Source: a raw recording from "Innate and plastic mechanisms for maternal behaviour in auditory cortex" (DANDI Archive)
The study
Isolated mouse pups emit ultrasonic distress calls, and virgin females can learn to retrieve them while co-housed with a mother and litter. The authors image calcium in excitatory or inhibitory neurons of female auditory cortex during tones, pup calls and tempo-morphed calls, to ask how much call sensitivity is innate and how experience and oxytocin shape it.

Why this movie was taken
It belongs to a series following mouse NV28 (C57BL/6 virgin female, tested for retrieval every 12 h) at baseline, first retrieval and 24 h later; this is the first-retrieval stage. Two-photon imaging in vivo of a calcium indicator (name not recorded) in inhibitory neurons; a cell brightens as calcium rises with firing. Prototypical pup calls (with the most common interval between syllables) were played; sound times are not stored. One grey panel, 58.62 s, about 0.26 s per frame, excerpted from a longer recording (raw frames 365-598 of 1220). A 5-frame (1.3 s) running mean and slight smoothing blur fast events; contrast is fixed; motion and bleaching are uncorrected. Flickering grain is photon noise. Scale, depth and orientation are unknown. The clip was not chosen for its content and may be uneventful.

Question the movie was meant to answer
Do inhibitory neurons in auditory cortex change their calcium signal while pup calls are played at this stage, and if so which cells and how?

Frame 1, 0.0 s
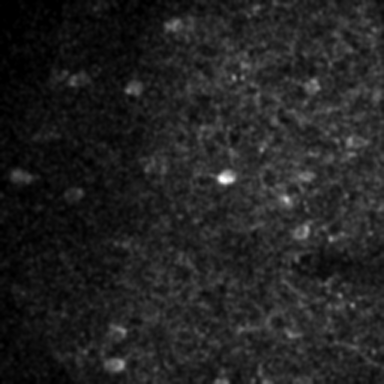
Inhibitory neurons in the auditory cortex of an awake or lightly behaving state we cannot judge here sit as scattered cell bodies, about fifteen recognisable, within a mesh of their own labelled neurites. The small dark gaps in that mesh are probably unlabelled cells, mostly excitatory neurons, and the larger dark patch is probably a blood vessel. In cortex generally, these GABA-releasing cells are driven by thalamic and local excitatory input, and they set the gain, timing and selectivity of excitatory responses to sound. When they spike, calcium enters through voltage-gated channels and the indicator brightens, then fades over about a second as calcium is cleared. The experiment asks which of them respond to pup calls in a virgin female that has just begun retrieving, a stage at which inhibition may be adjusting to the calls.

At this moment one compact soma near the centre, with a thin process leaving it, far outshines the rest. It may be firing, or it may simply hold more indicator or have high resting calcium; one frame cannot separate these. Most other somata are dim, and one to its lower right is a ring, as expected when indicator is excluded from the nucleus. They provide the baseline for later changes.

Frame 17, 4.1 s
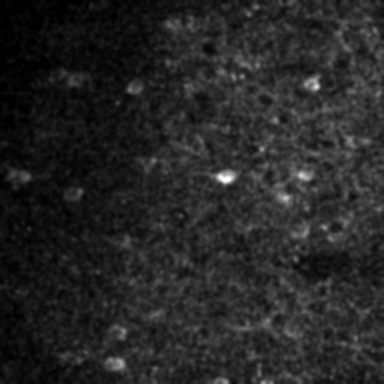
Two or three inhibitory neurons on the right side may have begun to raise their calcium, but the tissue also seems to have shifted in depth, so this is not yet secure evidence of firing. The upper-right soma shows a clearer ring from about 2 s and is brightest at 4.1 s. The soma right of the brilliant central cell is also brighter at the end, and its lower-left neighbour dims, then recovers. Shared excitatory drive, perhaps from a call, could recruit such cells together, but the sound times are unknown. Over the same interval, dark cell-sized gaps sharpen, the topmost soma loses its compact form and the lower-right ring cell fades, as expected if brain movement brings a different slice into focus.

The central neuron stays bright throughout, with no visible decay. This argues against one brief burst before the clip and favours sustained firing, high resting calcium or abundant indicator.

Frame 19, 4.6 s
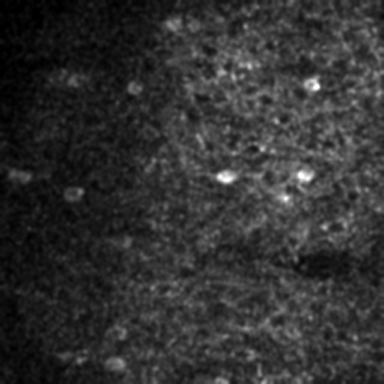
The inhibitory network is probably entering a shared rise in calcium that reaches across the whole field. Within half a second the mesh of dendrites and axons around the central cells brightens by about 40%, the soma right of the central cell climbs by more than half until it nearly matches it, and the upper-right, topmost and most left-hand somata rise too. A volley of excitatory input would do this, because calcium enters many fine processes at once while only the most strongly driven somata stand out. A pup call could supply that volley, but so could movement or arousal: in visual cortex, running raises the activity of all three main inhibitory classes during visual stimulation (PMC5030095).

The central neuron scarcely changes, the lower of the two lower-left somata dims, and the vessel-like gap stays dark beside a brighter mesh, so extra illumination is unlikely. Some refocusing is probably mixed in, because the central neuron's thin process fades and the ring cell below the rising pair is nearly lost. Yet the tissue hardly moves sideways, and a new plane would be expected to dim many cells as it brightens others.

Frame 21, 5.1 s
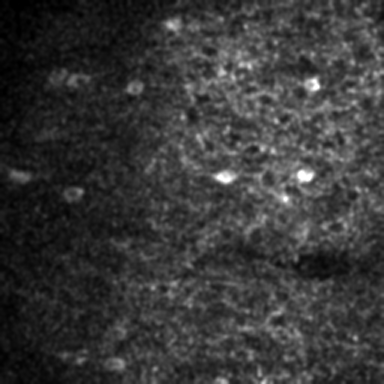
The shared calcium rise in the inhibitory network is still growing. The neurite mesh brightens by roughly another sixth, the soma right of the central cell matches or slightly exceeds the central cell, and the upper-right ring cell brightens further as its gap partly fills in. On the left, the two upper-left somata, their neighbour and the two cells further left brighten as well, by about a seventh to nearly half in half a second. The pair at upper left becomes two distinct ring-like somata largely because both now stand out from their surroundings. Cells so far apart rising together fits a common excitatory drive, with spikes adding calcium faster than pumps and buffers remove it. The 1.3 s running mean turns even an abrupt burst into a gradual climb, so the slope does not time the firing.

A small change of plane may still contribute: the faint cell toward lower left disappears and the central soma looks more tapered. It cannot easily explain a gain shared by almost every cell while the vessel-like gap stays dark. No link to a call can be made.

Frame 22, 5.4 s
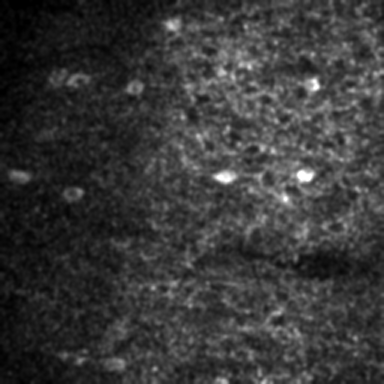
The shared calcium rise reaches its plateau, so entry across the inhibitory network roughly matches clearance. The mesh near the central cells stands at nearly twice its quiet level and brightens no further. The soma right of the central cell is more than twice its quiet brightness, though partly clipped by the fixed contrast, which could hide a further rise. Cells are not all at the same point: the upper-right ring cell has begun to dim, mainly on its left side, while the upper-left somata, the topmost soma and the far-left cell still climb. They could differ in how long they fire or how quickly they clear calcium, but a slightly different cut through each soma could also shift their peaks.

The tissue is steady at this moment, and the vessel-like gap remains dark. The central neuron stays within its usual range, so it is either not recruited, or already so bright that a modest rise is hidden. Its indifference shows that the event is not a uniform gain in light.

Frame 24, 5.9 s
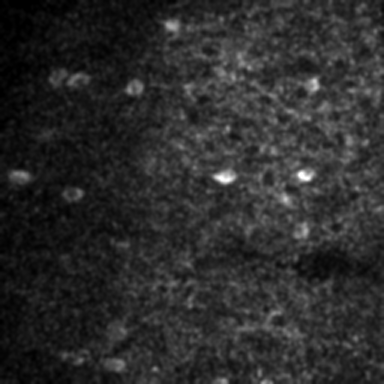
The shared calcium signal of the inhibitory network is subsiding, probably because the common drive has stopped and pumps now win. The mesh loses about half of its increase within half a second, and the upper-right ring cell, the small bright spot below the central pair and the soma right of the central cell fall with it. The left-hand somata trail behind: the far-left cell still gains slightly, their neighbour near the upper-left pair dims only a little, and the others have only begun to dim. They rose with the network and now leave it late, which fits slower clearance or longer firing, or a change of cut that favours them.

The fall begins while the tissue is still almost stationary, so it does not simply follow a return to an earlier plane. The soma above the vessel-like patch and the faint one toward lower left become easier to see partly because the mesh around them sinks. The 1.3 s average stretches the event, which could therefore have lasted only about a second.

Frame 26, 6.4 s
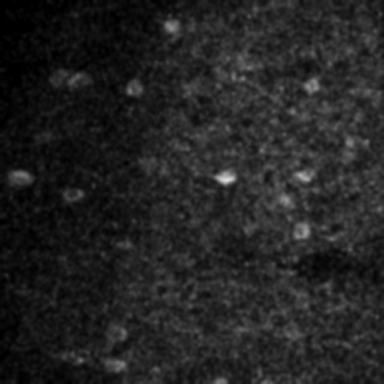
The inhibitory network completes its return to a quiet calcium level, with the mesh now within a few percent of where it began. The soma right of the central cell drops to a thinner, crescent-like cut, the upper-right cell dims to a modest ring, and the upper-left pair fades and blurs. The whole episode lasted about two seconds as seen here, and perhaps half that before averaging, which fits a brief volley followed by rapid clearance.

The tissue also shifts now, at the end of the episode. The ring cell above the vessel-like patch regains a complete ring while the central neuron dims by about a fifth, and such opposite changes fit movement. Because the mesh and most somata had already lost much of their signal, this shift explains the last change of shape better than it explains the rise. Movement could still be linked to the event, since an animal that moves may also be aroused.

The central neuron remains the brightest soma, which favours abundant indicator or high resting calcium.

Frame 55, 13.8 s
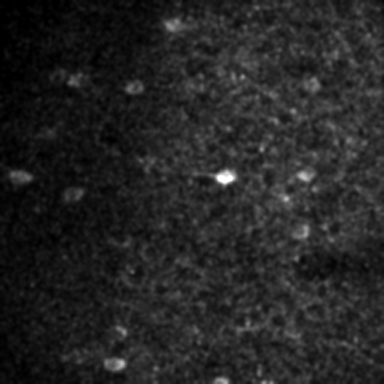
The inhibitory network is quiet, and the central neuron's slow changes mostly follow tissue movement. Its soma brightens by about two thirds from 6.4 s to about 10 s, when it fills the top of the fixed contrast, stays high at 11.3 s, falls by 12.5 s and partly recovers by 13.8 s. The tissue shifts one way as it brightens and back again as it dims at 12.5 s. The ring cell above the vessel-like patch nearly vanishes at 10.2 s, when the central soma is fullest, so the two seem to trade places as the plane moves.

A fuller cut through a soma rich in indicator would explain most of this. Some extra firing is possible, because the displacement does not account for all of the change, but no other cell supports it. The right-hand soma stays weak until a slight recovery at the end, and the neurite mesh does not brighten. These movements leave the mesh almost unchanged, unlike the field-wide rise at 5 s, which strengthens the case that the rise was real.

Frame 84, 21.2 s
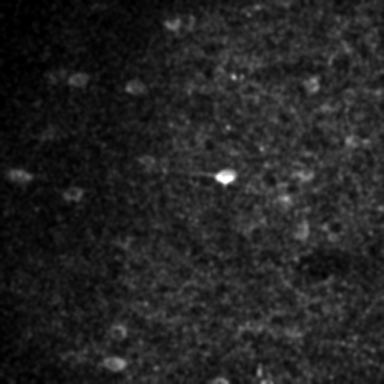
The lower of the two lower-left inhibitory somata produces a large, isolated calcium rise, probably a period of firing. It climbs from about 13 s, peaks near 15.3 s at roughly 75% above its usual level, and returns to baseline by 18.7 s. A rise over two seconds and a fall over about three suggests repeated spikes followed by clearance. The soma keeps its outline while it brightens. Its upper partner is faint around the peak, dimmest at about 16.6 s, and comes back as a ring by 18.7 s, so a changing cut contributes something. The same displacement at other times has not made the lower cell this bright, and the mesh in the lower field rises slightly with it, so firing is the better reading.

The central neuron stays brightest but is not steady: it is fullest near 15 s, falls by about a quarter by 18.7–19.5 s, and is fuller again near 21 s, with clipping hiding part of this. The ring cell above the vessel-like patch strengthens as the central soma weakens, again as expected from movement. No field-wide rise appears, and no call response is identifiable.

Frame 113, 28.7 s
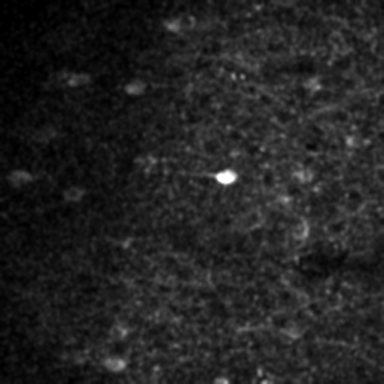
The central inhibitory neuron dims twice and refills, most likely because brain movement changes the cut through its soma. It falls from the top of the fixed contrast by 22.5 s, stays lower at 23.8 s, is bright again by 25.1 s, sags once more near 26.5 s and is fullest around 28 s. The deeper dip coincides with a displacement like the one that accompanied its dip at 12.5 s, and the ring cell above the vessel-like patch strengthens as the central soma weakens. Slackening and resuming fire remains possible, because that ring cell is still clear at 25 s after the central soma has recovered, but the tissue has then shifted in another direction, so the two cells need not change in step.

The small bright spot between the two cells peaks near 22.5 s by itself, and could be a bouton, dendrite or grazed soma. The neurite mesh stays at its quiet level throughout. Without a shared rise or sound times, a call response remains unidentified.

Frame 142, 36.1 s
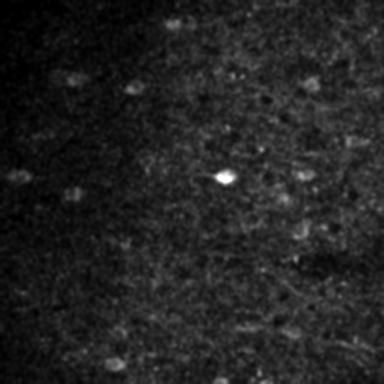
The central inhibitory neuron loses up to a third of its signal and then largely recovers, and focus explains enough of this that no firing change is secure. Its soma dips near 30 s, partly refills, shows a darker upper part, is dimmest near 34.5 s and is fuller again at 36.1 s. Both dips coincide with the same backward shift of the tissue. The dark part could be nucleus or simply uneven indicator in this cut. The soma never approaches its neighbours' level, so high resting calcium or abundant indicator still sets its baseline.

The other cells behave as if the brain rocks between two planes. The ring cell above the vessel-like patch is clearest at 29.9 and 34.8 s, when the soma right of the central neuron is diffuse or weak. That soma and the far-right cell sharpen at 32.3 and 36.1 s, as the ring weakens. Alternation like this is hard to get from shared excitation, and the mesh stays flat. No call response is identifiable.

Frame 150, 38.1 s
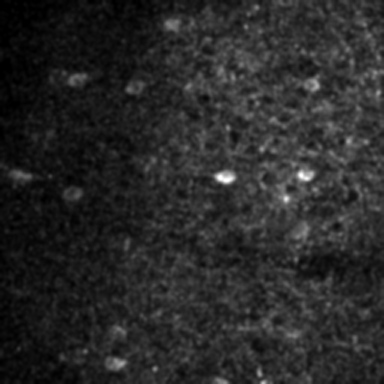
The inhibitory network probably enters a second shared rise in calcium. From about 37.5 s the soma right of the central cell grows from a weak crescent to near the contrast ceiling, the neurite mesh around it gains about a third, and the small bright spot, the upper-right ring cell, the topmost soma and the right member of the upper-left pair brighten too. The two somata further left gain less. The central neuron again does not join and dims slightly, which argues against a uniform rise in light. Recurrence in many of the cells and neurites that rose at 4.6–5.4 s suggests that a common excitatory drive, from a call or arousal, recruits them again.

Return to a particular plane could produce a similar pattern, and the central neuron's process fades as before. However, no clear change in the tissue's fine structure precedes the brightening, and there is little displacement as it begins. Movement-linked arousal remains a plausible source of the drive, but without sound times no call response can be assigned.

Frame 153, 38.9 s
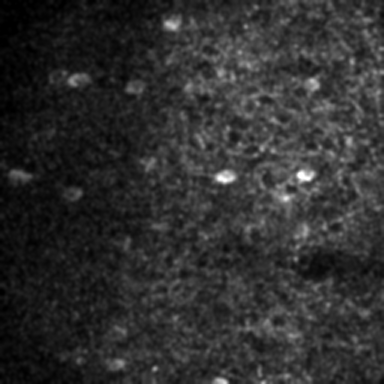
The inhibitory network's second calcium rise reaches its peak. The mesh gains a further fifth and stands about half above its quiet level, and the soma right of the central cell is about twice its quiet brightness and near the contrast ceiling. The topmost soma turns compact and bright, the upper-left pair continues to brighten, with its right member close to double, and the upper-right ring fills in. Calcium entry therefore still exceeds clearance in much of the network, although the 1.3 s running mean could prolong a shorter burst. The central soma changes little.

The lower of the two lower-left somata dims while the others rise, and the cell above the vessel-like patch narrows to a streak, so recruitment is not universal and some refocusing is probable. The fine pattern of bright neurites resembles that at 4.6–5.4 s. Either the same neurites are driven again or the same plane returns, but the breadth of the increase, with the vessel-like gap still dark, favours shared activity. No call response is identifiable.

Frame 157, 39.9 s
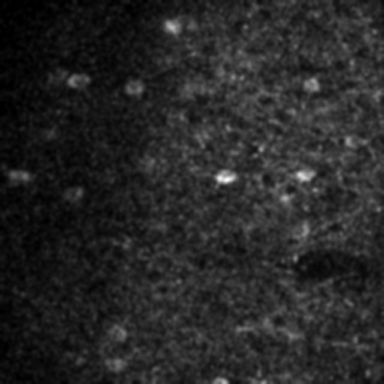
The shared calcium rise in the inhibitory network is subsiding, much as at 5.9 s, and clearance after a brief common drive is the simplest cause. The mesh loses about two thirds of its increase over the second, and the soma right of the central cell, the small bright spot below it, the upper-right cell and the upper-left pair all dim. The neighbour of the upper-left pair peaks later, near 39.4 s, and has barely dimmed, so some left-hand cells again trail. The running mean smooths any abrupt stop into a ramp.

Movement joins late in this interval: the tissue begins to shift at about 39.7 s, after the decline has started, as the central soma dims by roughly an eighth and the upper of the two lower-left somata regains its ring. The vessel-like gap looks wider with a sharper edge, for which a new cut is likelier than dilation. The right-hand soma keeps its form, which fits falling calcium at least as well as a change of focus.

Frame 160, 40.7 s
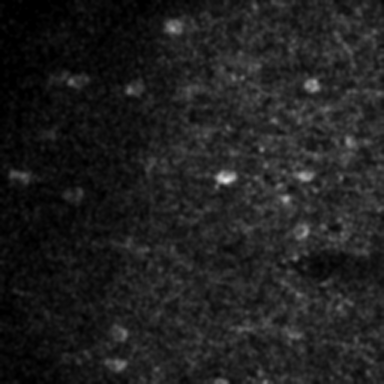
The inhibitory network finishes its second episode, with calcium in the neurites back to or slightly below its quiet level. The soma right of the central cell dims steadily and flattens by 40.7 s, and the topmost soma and upper-left pair fall with the mesh. This repeats the order seen at 5.9–6.4 s: the shared signal is already falling, then the tissue shifts as the decline ends.

That shift explains the remaining differences. The ring cell above the vessel-like patch goes from a partial rim to a complete ring, the central neuron's short process becomes clearer, and the central soma dims further. The upper-right cell becomes a fuller ring and holds its brightness while the mesh falls, so it may be cut more favourably now or be clearing calcium more slowly. Its independence does not undo the joint rise, because cells driven together need not decay together. An animal that moves at the end of each episode could also have been aroused during it, but no call response can be identified.

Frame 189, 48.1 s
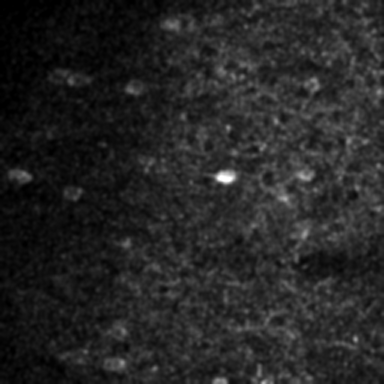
The lower of the two lower-left inhibitory somata again fires on its own, or at least shows a second isolated calcium rise like that at 15 s. It brightens from about 43.5 s, peaks near 45.2 s at roughly 70% above its usual level, and is back near baseline by 46.8 s, while no other soma shows the same rise and fall. Its upper partner stays near its usual brightness this time, so a different cut through the pair explains the event less well. The mesh lifts by only about a tenth just before the peak, so any shared drive is weak. Recurrence with a similar size and shape favours a cell that bursts at intervals.

The central neuron regains the contrast ceiling by 42 s, is fullest near 43 s, dips near 44.2 s and holds an intermediate level afterwards, as the tissue shifts slightly back and forth. The soma to its right stays a dim crescent and the upper-right cell fades to a thin ring. No shared response to a call is identifiable, although the mesh begins to brighten at 48.1 s.

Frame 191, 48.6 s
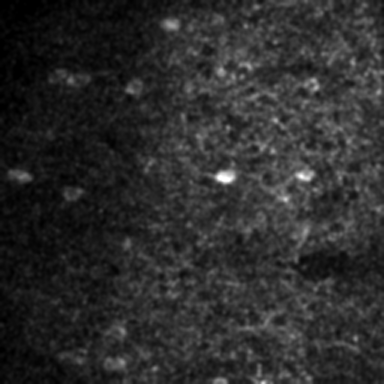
The inhibitory network enters a third shared rise in calcium, after those at 4.6 and 38 s. In half a second the soma right of the central cell gains nearly half of its starting brightness, and the mesh gains about a quarter and sharpens. The topmost soma, the upper-left pair and its neighbour, and the second cell further left brighten as well. A common excitatory drive would recruit cells and fine processes this widely.

The central neuron keeps its thin process and its brightness, so the local cut has changed little there, and the vessel-like gap looks darker only because the tissue around it brightens. The tissue hardly shifts sideways during the climb. The cell above the vessel-like patch is a streak, as at 38.9 s, so a small change of plane is probably mixed in. Movement or arousal could supply the drive; in visual cortex, inhibitory classes differ in how strongly state drives them (PMC9279161). Three irregularly spaced rises cannot be tied to calls without sound times.

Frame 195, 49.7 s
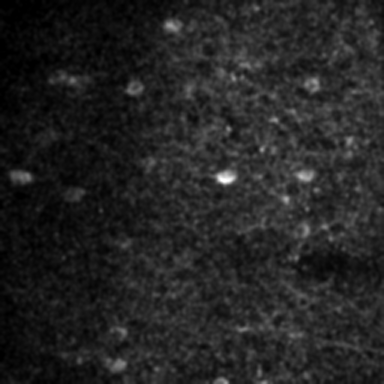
The inhibitory network holds its third shared rise for less than a second and then lets it go, most simply because a brief drive stops and calcium is cleared. The mesh is level until about 49.1 s and falls through 49.4 to 49.7 s. The soma right of the central cell holds slightly longer, to about 49.4 s, then drops by a fifth, perhaps because fine processes with their high surface-to-volume ratio clear first. The left-hand somata trail once more: the upper-left pair, its neighbour and the far-left cell peak near 49.4 s and only begin to dim at 49.7 s.

Refocusing accompanies the end of the fall, as in the first two episodes. The tissue shifts after 49.1 s and mainly after 49.4 s, the cell above the vessel-like patch turns from a streak to a partial ring, the upper-right cell becomes a rounder ring and the upper-left pair starts to blur. The shift comes mostly after the mesh has begun to fall, so it cannot by itself explain the rise. The central soma dims only slightly. No call response is identifiable.

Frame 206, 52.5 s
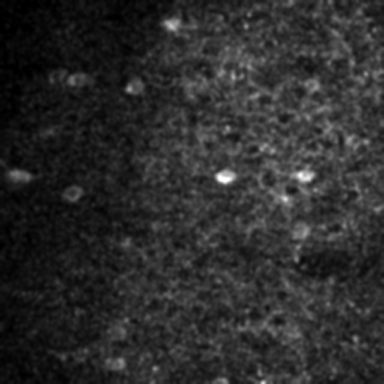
The inhibitory network starts a fourth shared calcium rise, this time in two steps. After a quiet dip at 50.2 s, the soma right of the central cell, the topmost soma and the upper-left pair strengthen modestly to about 51.5 s, with little change in the mesh. From 52.0 s the mesh jumps to about 40% above its quiet level by 52.5 s, the right-hand soma nears the contrast ceiling, and the small bright spot, the upper-right cell and the left-hand somata rise together. A weak drive followed by a stronger volley would give this order, though the running mean blurs it.

Movement contributes to the first step, because the tissue drifts between 50.2 and 51.5 s and the topmost and upper-left somata change their outlines before the mesh responds. During the stronger step it shifts little. The upper-right cell is weaker than at 4.6 s but does rise by 52.5 s, so it remains part of the group. The central neuron dips slightly near 50.7 s, refills, and does not follow the volley. No call response is identifiable.

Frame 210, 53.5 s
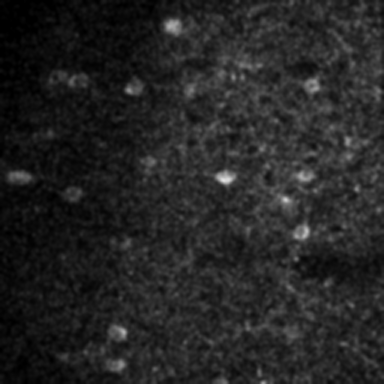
The inhibitory network leaves its fourth shared rise, and the cells drop out in sequence. The mesh holds until about 53.0 s and then falls to near its quiet level by 53.5 s. The soma right of the central cell declines first, from about 52.7 s to a dim ring. The small bright spot and the upper-right cell peak near 53.0 s, and the topmost soma and several left-hand somata near 53.0–53.2 s. Falling calcium after a brief common drive would do this, with differences in firing and clearance spreading the peaks.

The tissue shifts as the fall proceeds, as at the end of the earlier episodes, so part of the sequence reflects a changing cut. The upper-right cell and the cell above the vessel-like patch become fuller rings, and the upper of the two lower-left somata keeps brightening after the mesh has fallen, which fits refocusing or a late discharge in that cell. The central soma dims by about a fifth as the shift proceeds. No call response is identifiable.

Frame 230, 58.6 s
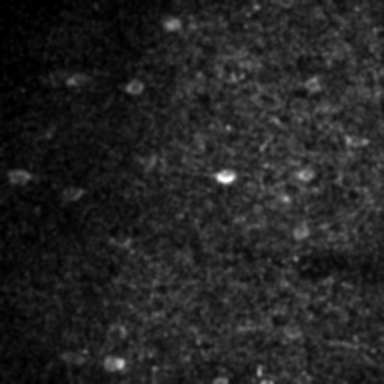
The inhibitory network is quiet again, and the central neuron shows its lowest signal before recovering, most likely because the tissue shifts. Its soma bottoms out at about 54 s, when displacement is largest, refills by about 56 s, sags near 57 s and ends at a middling level rather than on its earlier plateau. The soma to its right stays a dim, partial ring and the mesh does not brighten, so this is not a shared volley. Abundant indicator or high resting calcium still probably sets its baseline.

The cell above the vessel-like patch and the upper of the lower-left somata fade from about 54 s as the tissue moves back, and one of the upper-left pair is nearly lost. The lower of the lower-left somata begins to brighten after about 56.5 s and is still rising at the end, when it is about a quarter above its usual level. Its partner had already faded by 55.8 s and changes little during this climb, so the rise is not a simple exchange between the two and may be the start of another burst like those at 15 and 45 s. The clip ends with no identifiable call response in any cell.

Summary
Inhibitory neurons in auditory cortex receive thalamic and local excitation and shape how strongly, when and how selectively excitatory cells respond to sound; firing should raise their calcium and indicator signal. Here about fifteen labelled somata lie in a mesh of labelled neurites, with gaps probably left by unlabelled cells.

Four times, at about 4.4–6.1, 37.6–40, 48.4–49.7 and 52–53.5 s, calcium probably rises across much of this network for one to two seconds. The mesh near the central cells gains about 87, 53, 39 and 40%, the soma right of the central cell 67–135%, and the topmost, upper-right and upper-left somata rise too. In the first episode nearly the whole field brightens, the vessel-like gap stays dark and the central soma does not join, which argues against extra light. Brain movement is mixed in, mainly as each episode ends. Similar shifts at other times leave the mesh within a few percent, so shared calcium entry is better supported than refocusing alone.

The lower of the two lower-left somata has separate rises of about 70–75% near 15.3 and 45.2 s. The central neuron stays brightest, and its slow dips largely follow tissue displacement.

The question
The movie answers this in part. Inhibitory neurons do change their calcium signal: many cells and their neurites rise together four times, and one lower-left cell rises twice, nearly alone. Whether pup calls cause any of this cannot be said, because sound times are missing and the four peaks, at about 5.3, 38.9, 48.9 and 52.6 s, are irregularly spaced. Arousal or movement could supply the same drive. The soma right of the central cell is the clearest member of the shared events, while the central neuron does not take part visibly, though its peak is clipped. Lack of an assignable response does not show that these cells ignore calls.

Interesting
1. The shared rises recruit somata and neurites across the field, with several left-hand somata peaking a few tenths of a second late, and the tissue shifts as each one ends. In visual cortex, running raises activity in several inhibitory classes (PMC5030095), whereas in auditory cortex movement lowers sound-evoked firing on average (PMC6751373). In a recording of apparently the same field a day later, with a different call set, the mesh again rises by over half while the bright central soma does not, so this is not a single accident. I am fairly sure of shared activity and unsure of its cause. Axial movement can mimic activity (PMC7318612), so fast volumetric imaging with a reference fluorophore, sound times, pupil and running records would test it.

2. The lower of the two lower-left somata rises twice with a similar size, over two to three seconds each time, and is rising again at the end. This suggests a cell that bursts at intervals with its own drive, though a changing cut contributes at 15 s. Cell-type labelling and targeted electrical recording would show whether it fires and what drives it.

3. The central neuron is the brightest soma through the clip yet stays out of the shared rises. It could be a cell holding excess indicator, one with high resting calcium, or an inhibitory subtype that this drive does not reach. Its brightness is certain, its cause is not. A calcium-independent fluorophore and subtype labelling would separate these.

